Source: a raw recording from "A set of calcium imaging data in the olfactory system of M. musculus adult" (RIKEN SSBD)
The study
Two-photon GCaMP imaging in living adult mice at several levels of the olfactory system (sensory neurons, their axon terminals in glomeruli, mitral/tufted cells), comparing activity during nasal airflow and during odors at several dilutions.

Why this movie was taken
It is one recording of many, not chosen for what it shows. A tracheotomized mouse expresses GCaMP3 (brighter when calcium rises) in olfactory bulb mitral/tufted cells; that these are dendrites in glomeruli is inferred. Artificial sniffing, one cycle per 0.6 s (inferred). Odor "Hex" (hexanoic acid or hexanal) 1:100, read from the file label, lasts 12 s; onset near 55 s (so end near 67 s) is inferred, not recorded. Both panels show the same 286 x 24 µm strip, 0.66 µm per pixel. Top: gray fluorescence, fixed contrast, lightly smoothed. Bottom: dF/F against the mean of 48-53 s, 4 µm blur: black no change, red +30%, yellow +80%, white +150% or more, blue -25%, cyan -50%. 292 frames, 0.096 s apart, each the mean of 3 scans, cover 48.0-75.9 s of an 81 s recording. The narrow strip limits spatial context; detector offset, motion and bleaching are uncorrected. No structures are labelled.

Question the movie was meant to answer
Does the calcium signal in this strip change around the odor period or with the sniff cycle, and if so where, when and in which direction?

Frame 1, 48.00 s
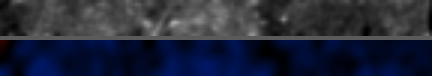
Mitral and tufted cells, the output neurons of the olfactory bulb, are expressing GCaMP3 here, probably in dendritic tufts inside glomeruli. In the mouse bulb, each glomerulus collects axons from sensory neurons sharing one odorant receptor. Those axons release glutamate onto the tufts; periglomerular cells restrain the tufts there, while granule cells restrain the same neurons deeper, on their lateral dendrites (PMC2727791), so an odor can raise calcium in one glomerulus and lower it in its neighbour. Many sensory neurons also respond to airflow itself, so artificial sniffing alone can drive rhythmic activity. The experiment asks how "Hex" changes that airflow-driven state and whether the change differs between dendritic territories.

The odor is not yet expected, and the dendrites are at rest or ticking over with the sniff. Resting GCaMP3 fluorescence fills mottled neuropil, with a thin oblique process crossing it. A dark gap, possibly a glomerular border or a vessel, separates this brighter neuropil from a dimmer stretch. Calcium signal sits slightly below its 48-53 s mean over much of the strip, most clearly in the brighter neuropil, with no strong activation anywhere. Such a broad, shallow dip would fit a trough between inhalations, but that mean includes any sniff-driven peaks, and one frame cannot separate a trough from slow drift or motion.

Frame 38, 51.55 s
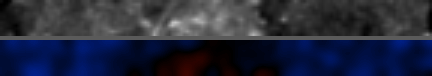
The dendrites are already following the artificial sniff in plain air, about 3.5 s before the odor is expected. Calcium rises and falls once per roughly 0.6 s in every territory. The rhythm is largest in the bright neuropil beyond the oblique process, the region farthest from the gap, at about 5% either side of its mean and with one beat reaching +13% near 50.0 s. It is about 2-3% in the neuropil beside the gap and in the dim territory, and single beats vary or fail there. In-plane tissue movement stays near 0.1 µm, so it is a poor explanation; focus movement is not measured.

The territories do not beat at the same moment. The far region peaks first, and the neuropil beside the gap and the dim territory follow about 0.1 s later. At 51.55 s the far region and the dim territory are therefore in a trough, about 7% low, while the neuropil beside the gap is still falling from a beat that reached +8% at 51.36 s.

Many mouse sensory neurons respond to airflow as well as odor (discussed in PMC7378796), so each inhalation probably releases a little glutamate onto these tufts, with strength and timing set by the receptor feeding each glomerulus.

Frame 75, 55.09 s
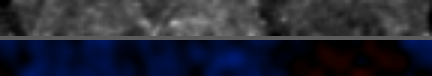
The tufts keep following the sniff in plain air, and no odor response has separated from that rhythm, although the inferred onset has just arrived. The neuropil beside the gap beats at 51.84 and 52.51 s, reaching about +10%, then weakens. The dim territory across the gap also beats, usually to +3-8%, so its faint rises before the odor are airflow-driven activity rather than noise. Strength varies from sniff to sniff: at 54.2 s the far region rises to +8% while the dim territory stays below its mean.

The beat at 54.8 s is the largest yet in the dim territory, about +9%, and +20% at a spot near its far side. It could be a first trace of odor reaching sensitive receptors, but it decays almost completely within one cycle, so a strong airflow sniff is at least as likely.

At 55.09 s the strip is in the following trough. Both bright regions lie about 5% below their means, and the dim territory has fallen back close to its own. Only a rise that outgrows these beats and persists would show an odor response.

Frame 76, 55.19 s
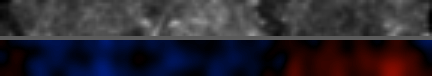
Calcium is rising again across the dimmer territory, as the next sniff begins to reach its tufts. In about 0.1 s the territory gains about 4%, to a mean near +5%, and the patchy signal beyond the dark gap becomes a nearly continuous rise roughly 90 µm wide, a plausible span for one mouse glomerulus (median effective diameter about 78 µm, PMC12686850). It is strongest at the spot on the side far from the gap, at about +15%, where raw GCaMP3 fluorescence also brightens. The brighter neuropil stays slightly below its mean, so a uniform detector shift cannot explain the difference.

The rise is still smaller than the airflow beat at 54.8 s, so its size does not yet reveal odor. It begins right at the expected onset, however, and GCaMP3 takes time to report calcium entry, so the response may still be climbing. Probably, sensory axons are releasing glutamate, depolarizing the tufts and opening NMDA receptors and voltage-gated calcium channels.

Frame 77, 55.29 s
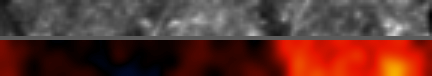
The tufts beyond the dark gap are now responding strongly and almost in unison. In about 0.1 s their calcium signal climbs from at most about +15% to roughly +30-45% across the territory, and to about +65% at the far-side spot that led the rise. Raw GCaMP3 fluorescence brightens too, bringing out thin processes beside the gap. This exceeds every earlier airflow beat, so an odor response is now the likeliest reading, although one unusually strong sniff is not excluded until it persists.

The rise falls off steeply at the gap, supporting a glomerular border. Sister tufts probably share a synchronous sensory volley; in other bulb studies, gap junctions and glutamate spillover within a glomerulus further recruit them. Slight focus movement poorly explains so large and territory-wide a change.

The brighter neuropil has started up in the same 0.1 s, gaining about 8-10% on both sides of the oblique process. Because it starts from about 5% below its mean, it has only just passed it, and so looks almost unchanged beside the stronger territory. Its rise could be the usual airflow beat or the beginning of a weaker odor response; there is no sign of inhibition.

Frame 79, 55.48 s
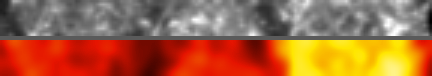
The tufts in all three territories are now responding together, on the same inhalation. In the brighter neuropil calcium climbs from near baseline to about +30% on both sides of the oblique process, while the leading territory reaches about +80% and its far-side spot about +110%. The rise noted there at 55.29 s was therefore the start of this response.

The bright neuropil looks late only because its response is small. Measured against its own first peak, each territory reaches half height at about 55.33-55.36 s, a spread below one frame. The far-side spot alone is slightly early, at about 55.29 s, so its dendrites may be driven harder or sooner than the rest of their territory.

The brighter neuropil responds as two regions, with a much weaker zone around the oblique process between them. With the gap, this suggests three dendritic territories, perhaps separate glomeruli. Scattered light from the leading territory is unlikely, because the farthest neuropil rises as much as the nearer part.

The inhaled odor, or a strong airflow volley, probably reaches receptors of differing sensitivity in the same sniff, setting the size of each response much more than its timing.

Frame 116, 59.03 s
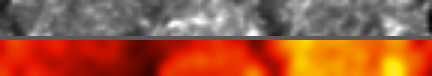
The tufts hold their calcium raised while beating with every sniff, so one strong sniff no longer explains the response; a sustained odor response is much likelier. Six beats pass in all three territories, near 55.6, 56.15, 56.72, 57.3, 57.9 and 58.5 s, and at 59.03 s a seventh is climbing. Between beats calcium falls by about 10-30%, so each odor-laden inhalation probably renews glutamate release before the last calcium is cleared. This is the airflow rhythm seen before odor, now about three times larger beyond the gap and beside it, and only slightly larger in the far region.

The response builds over the first two or three sniffs and then fades. Beyond the gap, beats reach about +113% at 56.15 s, with the far-side spot near +140%, and decline to about +80% by 58.5 s. The bright neuropil beside the gap falls from about +52% to +30%, and the farther region from +38% to +25%. Adapting sensory neurons, depressing synapses or periglomerular inhibition probably cause this, though falling odor delivery is possible.

At 59.03 s the neuropil beside the gap already exceeds its previous beat while the leader does not, so each territory weighs a given sniff differently. The gap and oblique-process zone remain weakly active, supporting stable territorial borders over tissue motion.

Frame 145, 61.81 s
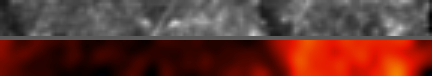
The tufts continue to beat with the sniff on top of their odor response, so the drop between 59.03 and 61.81 s is the trough of a cycle, not a shutdown. Beats peak in all three territories near 59.12, 59.7, 60.3, 60.94 and 61.5 s, with lows midway between, one cycle per roughly 0.6 s. Each inhalation probably renews glutamate release, and calcium is partly cleared before the next. The territories now peak within about 0.03 s of one another, whereas in plain air the far region led by nearly 0.1 s; a strong shared odor volley probably overrides their separate airflow timing.

Beyond the gap, the beats hold at about +60-65% and the lows at +35-40%, so the early fading has nearly stopped there. The bright neuropil beside the gap gives one strong beat of +40% at 59.12 s, then peaks of about +26-33%, with lows falling to about +7%. The farther region peaks at +16-29%. With odor still expected, the weaker territories lose more of their maintained calcium while keeping their beat, perhaps because weaker input adapts or is inhibited more.

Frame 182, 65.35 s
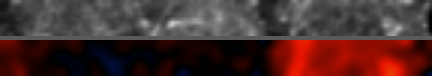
The tufts in all three territories still answer every inhalation; the strip looks dim at 65.35 s because it is in a sniff trough. Beyond the gap, the beat steps down from about +60% at 61.5 s to about +43% at 62.0 s, then holds at +43-48% through 65.07 s, with lows of about +20-27%. The far-side spot holds near +60-65%, and the dendrites beside the gap also stay above the rest of their territory. Dendrites there may receive stronger input, or clear calcium more slowly.

The bright neuropil next to the gap beats to about +17-26%, and its lows approach baseline. The farther region beats to about +8-15% and returns to baseline between sniffs; its slight dips below the mean are trough values and need not mean inhibition.

The odor drive has thus settled at a lower plateau rather than continuing to fail. Sensory adaptation or synaptic depression that reaches a steady state probably explains this, with inhibition balancing what remains; a constant, slightly lower odor delivery would look similar.

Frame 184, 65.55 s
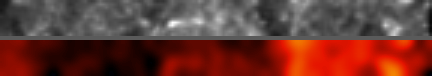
The tufts are answering the next inhalation, so the odor-period drive continues. From the trough at 65.35 s, calcium beyond the gap climbs from about +22% to +33%, reaching about +45% beside the gap and at the far-side spot. The bright neuropil next to the gap rises from its mean to about +13%, while the farther region goes from baseline to about +6%. Its earlier dips therefore belong to the sniff trough and not to lasting inhibition.

The territories turn upward together. By 65.45 s the leading territory and its bright neighbour have each covered less than a tenth of the coming rise, and all three climb clearly by 65.55 s. This fits the near-simultaneous start at odor onset: one inhaled volley reaches all the glomeruli at once, and receptor sensitivity probably sets how strongly each responds.

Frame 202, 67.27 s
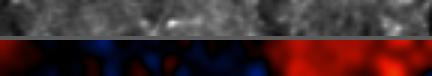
The tufts follow three more inhalations, with calcium peaking in all three territories at 65.74, 66.31 and about 66.9 s. Each odor-laden inhalation probably delivers a fresh glutamate volley, now with little further adaptation. Cyclic tissue motion poorly explains the swing, because in-plane movement stays below about 0.3 µm and the beat is far larger here than in plain air.

Beyond the gap, peaks ease only from about +52% to +44%, and the far-side spot from about +70% to +64%. The neighbouring bright neuropil still peaks at +17-25%, while the farther region reaches only +7-12%, hardly more than its airflow beat before odor. The odor may therefore add little there by now.

At 67.27 s the territory beyond the gap has fallen to about +19% and the bright neuropil to roughly its mean, slightly below the preceding sniff lows. This could be the expected odor end or a deeper trough. A missing or smaller next peak would support offset.

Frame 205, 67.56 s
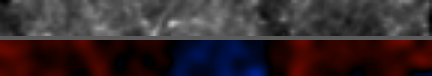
The tufts beyond the gap have missed the beat while the farther region keeps it, making odor offset the likeliest reading. The farther region rises on schedule to about +8% at 67.46 s, a beat of the size seen in plain air, so the inhalation did occur. The leading territory instead falls steadily from about +19% to +6%, far below its earlier sniff lows, and the far-side spot loses its excess. The dendrites beside the gap stay highest, at about +10%, so their calcium may clear more slowly. Without odor, sensory axons probably release too little glutamate there to replace the calcium being pumped out.

The neuropil next to the gap also misses this beat and sinks to about 5% below its mean. The same inhalation therefore drives one territory and not its neighbours, which suggests that input to the recently excited tufts is reduced, by adapted sensory neurons or by lingering inhibition. A late or weak sniff would have affected all three.

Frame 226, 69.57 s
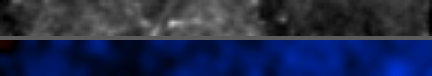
The odor response has ended, and the tufts beyond the gap have lost nearly all of the airflow beat they had before it. Their calcium crosses baseline at about 67.75 s, less than a second after the last odor beat, shows one faint bump near 68.0 s, and settles about 10-12% below its pre-odor mean. The far-side spot drops deepest, to about -17%. Airflow still arrives: the farther region beats at 67.94, 68.61 and 69.19 s.

The strongest responder is thus the least responsive to the sniffs that follow. In other work, a 30 s odor exposure reduced glomerular responses for minutes, mainly through adaptation of the sensory neurons themselves (PMC4585128). Adapted sensory neurons here probably release less glutamate with each breath of air, though periglomerular inhibition or synaptic depression would look alike. Part of the drop below baseline could simply be the loss of airflow-driven calcium included in the pre-odor mean. Bleaching or detector offset could deepen the low level, but neither would erase the beat.

The bright neuropil beside the gap sinks to about -12% at 68.42 s, silent for about two sniffs, then recovers to about -2% at beats near 68.7 and 69.3 s. At 69.57 s both bright regions are in a trough.

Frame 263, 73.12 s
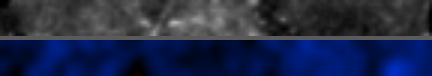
The tufts beyond the gap remain below their pre-odor level and almost without a beat, about 5 s after their odor response collapsed. Their calcium holds near -10 to -12%, and the far-side spot stays lowest at about -14 to -18%, while only a trace of the sniff rhythm, under 1%, remains. This duration makes brief potassium currents an unlikely cause; slowly recovering sensory adaptation, depressed synapses or prolonged inhibition fits better, each reducing airflow-evoked input. The level stays flat instead of sinking further, which argues against ongoing bleaching, and the fine dendritic structure holds its place.

The farther region still beats with every sniff, by about 4% either side of a mean slightly below its pre-odor level, so nasal airflow has not stopped. At 73.12 s it is in a trough.

The bright neuropil beside the gap lies between these two. It has only a weak beat, on which a slower dip is superimposed, to about -10 to -12% between 71.4 and 72.7 s, recovering to -5% by 73.12 s. That dip outlasts a single sniff; slow inhibition, varying airflow drive or slight focus change could produce it.

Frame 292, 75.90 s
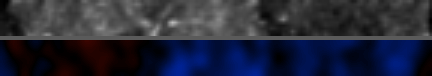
The farther bright region follows the sniff in plain air, nearly as strongly as before the odor, while the tufts beyond the gap are only beginning to recover. The farther region peaks near 73.4, 74.0, 74.6, 75.2 and 75.9 s, at about -2 to +4%, with lows of about -8% between, so repeated airflow activation is now well supported. In-plane movement stays small, and the whole region brightens together; focus movement with each sniff is not excluded but would not spare one territory.

Beyond the gap, calcium lies near -9% and eases to about -5% by 75.90 s, with the far-side spot at about -10 to -15%. A faint beat, about 1.4% in size and roughly half the pre-odor one, is returning there. The easing level and the returning beat together fit slow recovery of airflow-driven sensory input, or of inhibition or depressed synapses, and do not fit bleaching.

The bright neuropil beside the gap rises to about its mean at 74.1 and 74.7 s, then sinks to about -10% near 75.6 s, so its drive is less consistent. The movie supports a territory-specific odor response riding on a sniff rhythm present throughout, but cannot settle what silences the leading territory afterward.

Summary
Mitral and tufted cell dendrites, probably tufts inside glomeruli, take glutamate from sensory axons and are restrained by local interneurons. Before the odor, all territories already followed the sniff, one calcium beat per 0.6 s, about 5% in size in the far bright region and 2-3% elsewhere. From 55.2 s, all three territories rose on the same inhalation. Beyond the dark gap calcium reached about +113% by 56.15 s, against about +50% in the bright neuropil beside the gap and +38% in the far region. Every inhalation then produced a beat until about 66.9 s, about three times the airflow beat beyond the gap and beside it. Peaks faded over about 7 s to a plateau of +43-52% beyond the gap, while the other territories returned nearly to baseline between sniffs. The leading territory missed its next beat near 67.5 s, crossed baseline at about 67.75 s and settled 10-12% low, almost without a beat, while the far region kept following the air. By 75.90 s it had eased to about -5%, and a faint beat was returning. Adaptation, synaptic depression or lingering inhibition could explain this; bleaching or detector offset would not erase a beat.

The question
The movie answers most of it. Calcium rises around the expected odor period in all three territories, strongly beyond the gap and more weakly in both bright regions (55.2-55.5 s), and collapses from 67.0 to 67.75 s. Three repeat recordings of this field show the same rise and fall, within about 0.2-0.3 s, but without a valve signal or an odor-free trial the odor link remains an inference. Calcium follows the sniff cycle before, during and after odor, with the beat enlarged during odor. In-plane motion is too small to explain it; focus movement was not measured. After odor, the signal falls below baseline beyond the gap and, less steadily, beside it. The territory beyond the gap also loses most of its airflow beat, which indicates reduced drive or response; whether this is adaptation or inhibition is not established.

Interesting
1. The strongest responder becomes the least responsive to air. Beyond the gap, the airflow beat falls from about 3% to under 1% after odor and partly returns by 75.9 s, while the far region keeps about 70% of its beat. The far-side spot, which responded most, also ends lowest, near -17%. The same happens in all three repeats. Confidence is high for the loss and low for its cause; in other work, prolonged odor reduces sensory input itself (PMC4585128). Test by imaging sensory terminals in the same glomeruli, with several concentrations and GABA receptor block.

2. Odor aligns the territories. In plain air the far region peaks about 0.07-0.1 s before the others; during odor all peak within about 0.03 s, and the lag returns afterward. The repeats show the same alignment, with lags of about 0.03-0.1 s in air. Airflow may drive each glomerulus at its own phase, which a strong odor volley overrides. Confidence is moderate, because the lag is about one frame. Test with faster imaging and sniff-aligned averaging over dilutions.

3. At odor offset the neuropil beside the gap goes silent for about two sniffs, falling to about -12% at 68.42 s before its beats resume near 68.7 s, while the far region never misses one. A similar dip, of 9-13%, occurs in the repeats. Lingering inhibition or brief adaptation could cause it. Confidence is moderate for the dip and low for its cause. Test with simultaneous recording of sensory terminals and periglomerular cells.

